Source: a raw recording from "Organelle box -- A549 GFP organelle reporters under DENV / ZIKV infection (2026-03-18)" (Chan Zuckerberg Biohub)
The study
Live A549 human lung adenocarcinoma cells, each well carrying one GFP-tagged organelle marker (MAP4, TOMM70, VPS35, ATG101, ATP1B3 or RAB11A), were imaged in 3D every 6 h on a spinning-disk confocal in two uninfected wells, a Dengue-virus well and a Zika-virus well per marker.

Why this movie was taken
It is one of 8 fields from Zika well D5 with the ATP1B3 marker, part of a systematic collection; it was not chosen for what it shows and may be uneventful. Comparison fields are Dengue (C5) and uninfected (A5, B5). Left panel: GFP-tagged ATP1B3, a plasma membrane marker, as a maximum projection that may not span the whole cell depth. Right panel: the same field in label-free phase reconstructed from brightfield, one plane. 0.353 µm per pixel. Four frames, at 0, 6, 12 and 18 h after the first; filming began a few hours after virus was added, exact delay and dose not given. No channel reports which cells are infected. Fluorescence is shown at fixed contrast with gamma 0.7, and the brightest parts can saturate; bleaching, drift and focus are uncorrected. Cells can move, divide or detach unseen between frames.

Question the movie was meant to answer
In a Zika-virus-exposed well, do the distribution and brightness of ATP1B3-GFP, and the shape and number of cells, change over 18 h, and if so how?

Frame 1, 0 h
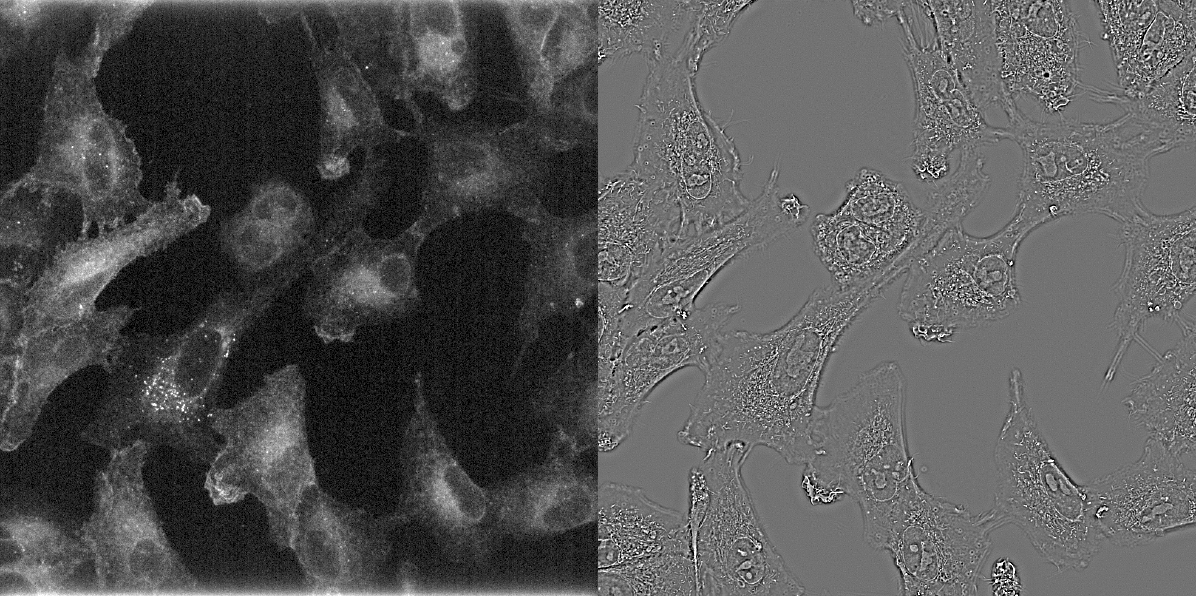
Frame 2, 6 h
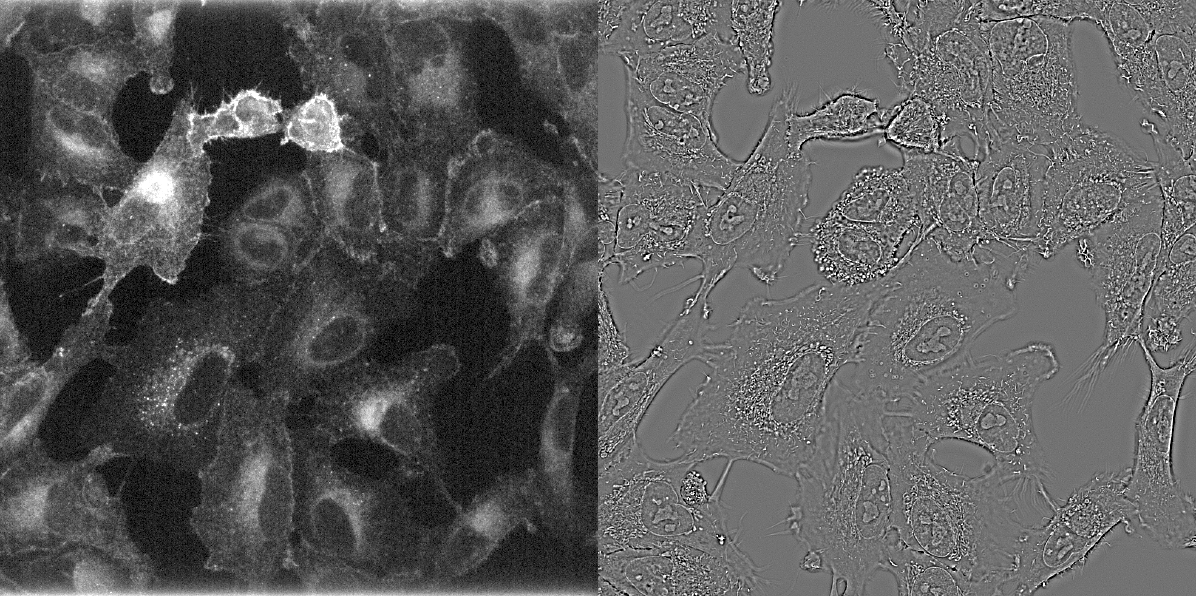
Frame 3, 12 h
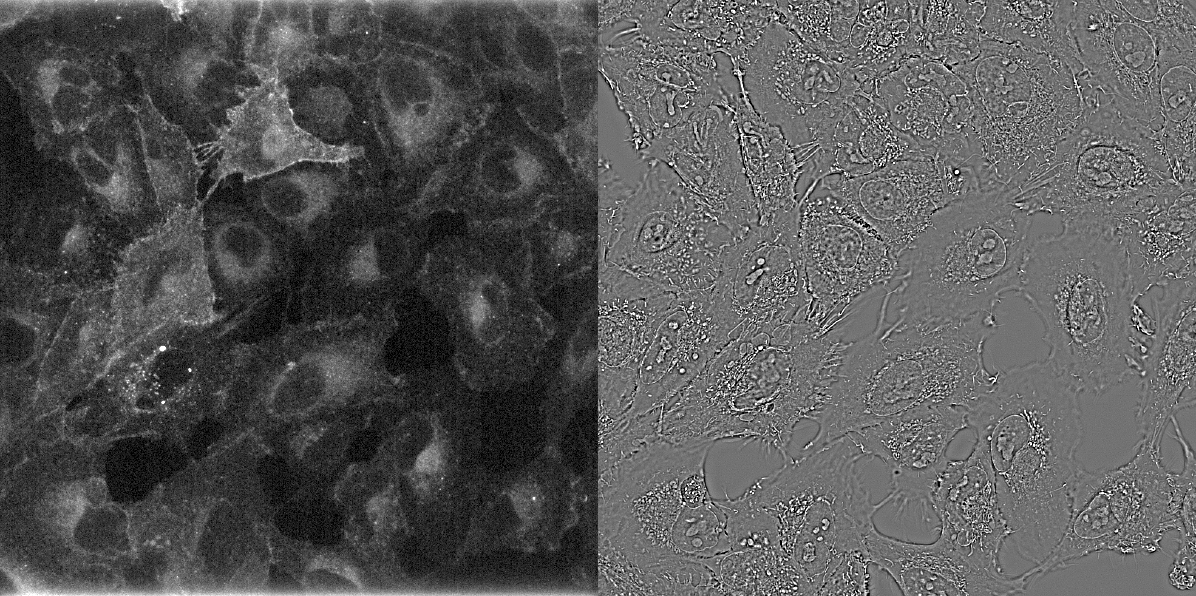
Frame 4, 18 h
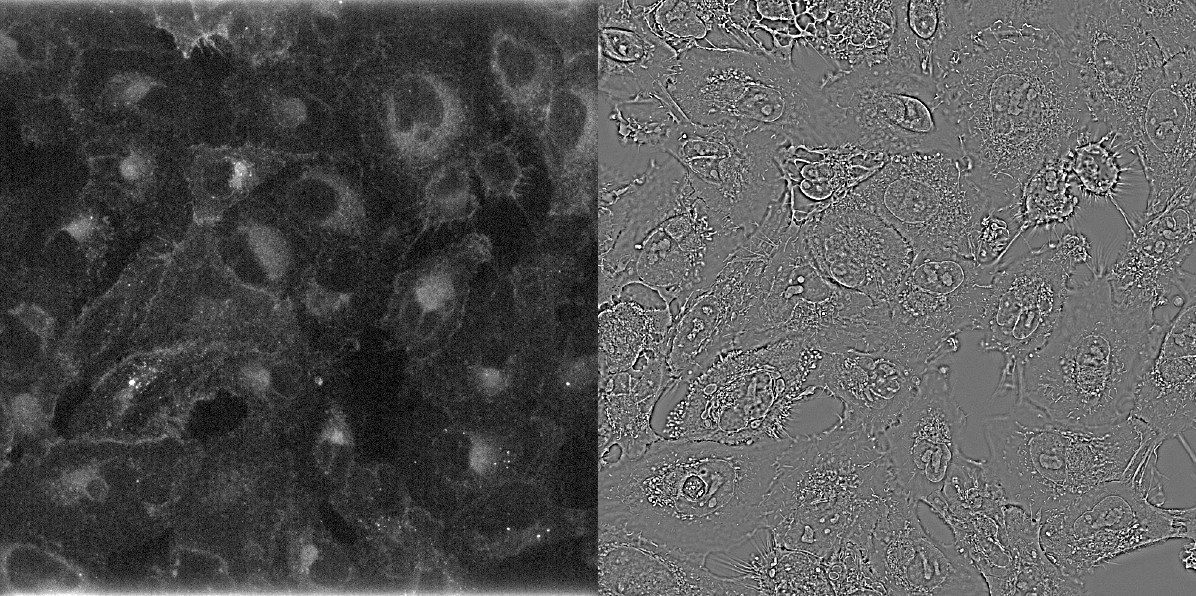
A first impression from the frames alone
ATP1B3 fades across the layer while a compact juxtanuclear pool remains. Seen: from 6 to 18 h cell bodies and edges dim, and many cells keep a small glow on one side of the nucleus in place of the broad haze seen at 0-6 h. Earlier measurements give a fall of about 44% here and 42% in a second field of this well, against changes within about 8% in uninfected fields, one of which became equally crowded. Known: surface Na,K-ATPase depends on continued synthesis and Golgi delivery, and flaviviruses can repress host translation and remodel ER. Inference: reduced synthesis or export, with a residual Golgi, recycling or gathered-ER pool, would produce both changes. Nearly every cell dims, so either infection is widespread, a bystander or well-wide factor acts, or the cause is technical. The cause is open.

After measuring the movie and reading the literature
Sodium-pump signal fades, leaving a patch beside nuclei
In 3 of 3 fields of one Zika-exposed well a fluorescent sodium-pump subunit dimmed by about 30% over 18 hours and compact patches remained beside many nuclei; one dengue field dimmed by 27%, while two uninfected fields did not dim and had few such patches at the end.

The tests that would settle the cause (infection stain, ER and Golgi labels, summed 3D signal per counted cell, surface or synthesis assays) cannot be run on this movie, so only the pattern is established.

ATP1B3 is a beta subunit of the sodium pump. In uninfected A549 cells here the tagged protein marks edges, a nuclear rim and a broad perinuclear haze, which reads as a large ER pool.

The fade is there. Background-corrected in-cell signal falls 42% from 6 to 18 h in the main field and 30% from 0 to 18 h; a few very bright cells at 6 h enlarge the first figure. All three Zika fields, from one well, lose 29-30% from 0 h and the single dengue field loses 27%; the two uninfected fields rise 7% and 11%, one while becoming nearly as crowded. The haze falls about as much as edge ridges or more. Some cells stay bright or keep a normal rim.

Against a loss per cell, field-integrated signal at 18 h is still 0.88-0.97 of its 0 h value in Zika fields. Cells were not counted, and a maximum projection of possibly partial depth can dim when cells spread or rise. Spreading may therefore supply part of the fade, though uninfected fields gained 28-41% integrated signal.

Compact rounded objects number 27 in three Zika fields at 18 h, against 10 at 0 h; two uninfected fields go from 6 to 4. Against this, one Zika field peaks at 6 h, dengue peaks at 12 h and ends at its starting count, one control frame reaches 7, and a cruder detector failed. The detector measures contrast, so a pool merely unmasked by fading haze would count too, and the pools are no brighter than the earlier perinuclear signal. In crops many are round and lie against or dent the nucleus; phase texture gives no sign that they exclude granules.

The likeliest explanation is the known one-sided Zika replication compartment collecting ER. In A549, Zika and West Nile replication complexes and calnexin-positive ER cluster beside the nucleus (PMC13288479), and elsewhere the compartment recruits ER while the Golgi disperses. Dengue and Zika repress host translation, which could cause the fade. A residual Golgi pool remains a serious rival. Bleaching alone does not fit rising controls, but a well-specific offset is not excluded.

No paper accompanies the archive. What is left as new is ATP1B3 as a live readout and its fade, not found in print.

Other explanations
1. Residual Golgi or recycling pool, unmasked as haze falls (about 35%). For: one-sided place; no gain in brightness; contrast-based detection. Against: many pools are round, large and dent the nucleus; in ZIKV-infected SNB-19 cells the Golgi becomes more dispersed. Both pools may coexist.

2. Bleaching, laser, focus or projection depth (about 15% as main cause of the fade). For: no correction; background varies by about 0.01; the maximum projection may miss part of the depth. Against: uninfected fields rise 7-11% on the same schedule, phase detail does not fall, thin lines stay visible. A separate offset would be needed in both virus wells.

3. Spreading, thinning or crowding (about 30% as an important contributor). For: coverage reaches 0.93-0.96 and integrated signal at 18 h is 0.88-0.97 of 0 h (Zika). Against: A5 reached 0.93 without fading and its integrated signal rose 28%; integrated signal in the Zika fields fell 25-36% from 6 to 18 h.

4. Change of cells in view (about 15% as contributor; explains part of the main field's 6 h peak). Against: medians fall in all three Zika fields.

5. Interferon, another bystander factor or a well difference (about 20%). Cannot be tested with one well per virus.

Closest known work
Nearest: PMC13288479 (opened): ZIKV/WNV in A549; replication complexes and calnexin ER gather on one side of the nucleus, about 16% of WNV-infected cells by 16 h and more later. Same cell line and geometry; fixed stains, no ATP1B3 in the passages read. What is left as new: only ATP1B3 as a live marker, and its fade.

PMC13517270 (opened): ZIKV compartment recruits ER beside the nucleus, Golgi more dispersed on its surface or core; SNB-19 cells.

PMC7708840 (opened): ZIKV makes a dense crescent of central ER in U87 cells with GFP ER markers.

PMC9640912 (opened): live DENV imaging, perinuclear ER reporter rises over 20 h; here the marker falls.

PMC5225315 (opened): DENV/ZIKV repress host translation; ATP1B3 not followed in the passages read.

PMC8648732 (opened): DENV/ZIKV expand the Golgi in BHK-21 and Vero cells; bears on rival 1.

PMC7363852 (opened): pump inhibitors block ZIKV; my term search found no ATP1B3 text and nothing on pump level or place in infected cells.

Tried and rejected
Hessian blob counts (a check crashed; a check did not separate virus from control, as dim fragments and ruffles were picked) were replaced by a multi-threshold rounded-object detector with overlays checked; it was chosen after the first failed, so its counts are exploratory. Phase texture inside/around the pool was 1.20-1.23 in Zika at 18 h, which goes against a granule-free body; control objects were too few (2-3 per frame) and too mixed for comparison. The statement that most 0 h hits were ruffles or debris was dropped, since several are ordinary perinuclear haze. Per-cell totals were not made, because nuclei were not counted. A folder 'other9' already in the data directory was not measured: five movies had been opened and its identity is not given. The reader's 44% and 42% were re-measured rather than taken over.

